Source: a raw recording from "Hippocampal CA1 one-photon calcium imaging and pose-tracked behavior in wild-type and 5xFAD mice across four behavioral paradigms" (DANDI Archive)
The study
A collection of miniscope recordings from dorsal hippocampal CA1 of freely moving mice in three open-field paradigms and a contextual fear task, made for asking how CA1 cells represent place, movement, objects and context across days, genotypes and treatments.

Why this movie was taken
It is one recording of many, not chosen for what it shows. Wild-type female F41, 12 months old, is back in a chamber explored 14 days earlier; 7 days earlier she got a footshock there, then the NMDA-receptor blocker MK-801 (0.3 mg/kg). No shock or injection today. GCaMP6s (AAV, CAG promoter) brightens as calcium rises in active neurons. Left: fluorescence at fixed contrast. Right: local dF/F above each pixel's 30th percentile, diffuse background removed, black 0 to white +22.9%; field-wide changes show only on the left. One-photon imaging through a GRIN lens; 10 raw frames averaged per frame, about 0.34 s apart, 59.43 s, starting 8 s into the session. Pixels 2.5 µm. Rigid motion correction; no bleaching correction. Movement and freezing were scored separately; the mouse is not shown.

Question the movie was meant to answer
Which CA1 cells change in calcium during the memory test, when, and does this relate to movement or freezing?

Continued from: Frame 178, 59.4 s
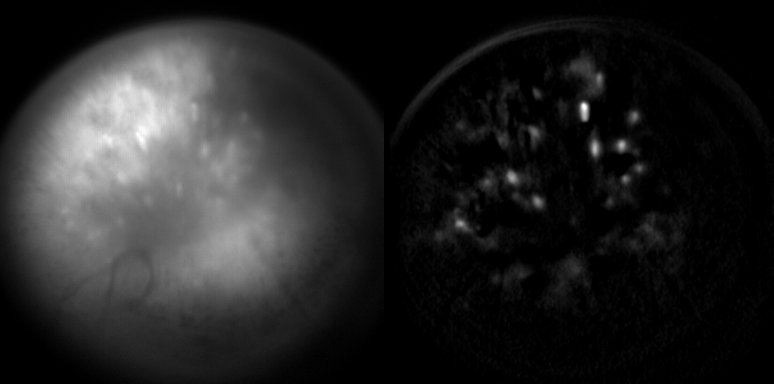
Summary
CA1 neurons fire sparsely. Spikes let calcium in, and GCaMP6s brightens quickly and fades more slowly, so each transient marks recent firing. Over this minute the active set kept changing. Elongated row cells and vessel-side cells were active at 0.0 s; mid-row neighbours and the last row cell fired in turn from 5 to 10 s. Activity then moved into the upper expressing region (10-22 s). After a quieter stretch, two neurons at the upper end of the row rose by 26.5 s. One faded. The other, the row-end cell, burst three times, near 26-27, 34-35.5 and 47-48 s, and lost calcium slowly after each. Several separate cells rose together at 33.9-35.6 s, then decayed differently. The dim-zone neuron peaked near 40.0 s and rose again at 46.7-47.3 s. A cluster beyond the row-end cell formed at 45.0 s and changed members until 57 s. New transients were under way at 58-59 s. Streaks and broad patches often changed with the lens-rim arc, so tissue shift contributes to them.

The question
Partly. The movie shows which resolvable cells changed and when: the mid-row burst at 5.0-5.4 s, the upper-row pair at 25.2-26.5 s, the cluster at 33.9-35.6 s, the dim-zone neuron at 38.9 and 46.7 s, the row-end cell again at 47.3 s, and the elongated cell at 57.8-58.1 s. Most onsets were staggered, without a sustained field-wide rise.

Set against the authors' scoring, cells fired in both states. Of 94 detected onsets, 39% fell in freezing, which filled 47% of the clip, a difference chance could produce. Onsets were somewhat more frequent when body motion was higher (rank correlation about 0.25-0.4, not reliable at every threshold), but image shifts also followed motion, so tissue movement could explain part of this. The 34-35 s group began just after a long freezing bout ended at 33.2 s, and the 47 s bursts fell at peak motion; the upper-row pair stayed high through freezing and the dim-zone neuron first rose during it. One minute from one mouse cannot establish a relation, and one session cannot show memory recall or an effect of MK-801. Field brightness fell about 17% by 33 s and then partly recovered, so bleaching alone does not explain the early declines.

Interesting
1. The row-end cell decayed with time constants of about 9-15 s after its bursts, against about 5 s in the dim-zone border cell. It could keep firing sparsely, clear calcium slowly, or be an interneuron, since CAG is not specific to pyramidal cells. Confidence: high for three bursts, low for cause. Test: full-session unclipped traces and cell-type labelling.

2. The elongated cell bursting at 58.1 s lies within about 1 µm of the mid-row burst cell of 5.4 s, so one neuron probably fired twice about 53 s apart. This could mean a return to the same place or behaviour. Confidence: moderate to high for identity, low for meaning. Test: source extraction, then alignment to position and freezing.

3. Separated cells rose within about two seconds after the long freezing bout, and another set near peak motion at 45-48 s. They could share an input linked to movement, or coincide by chance. Confidence: moderate for timing, low for coordination. Test: compare co-onsets with time-shifted traces around every freezing offset in the session, excluding motion frames, and look for the same groups in the pre-shock session.

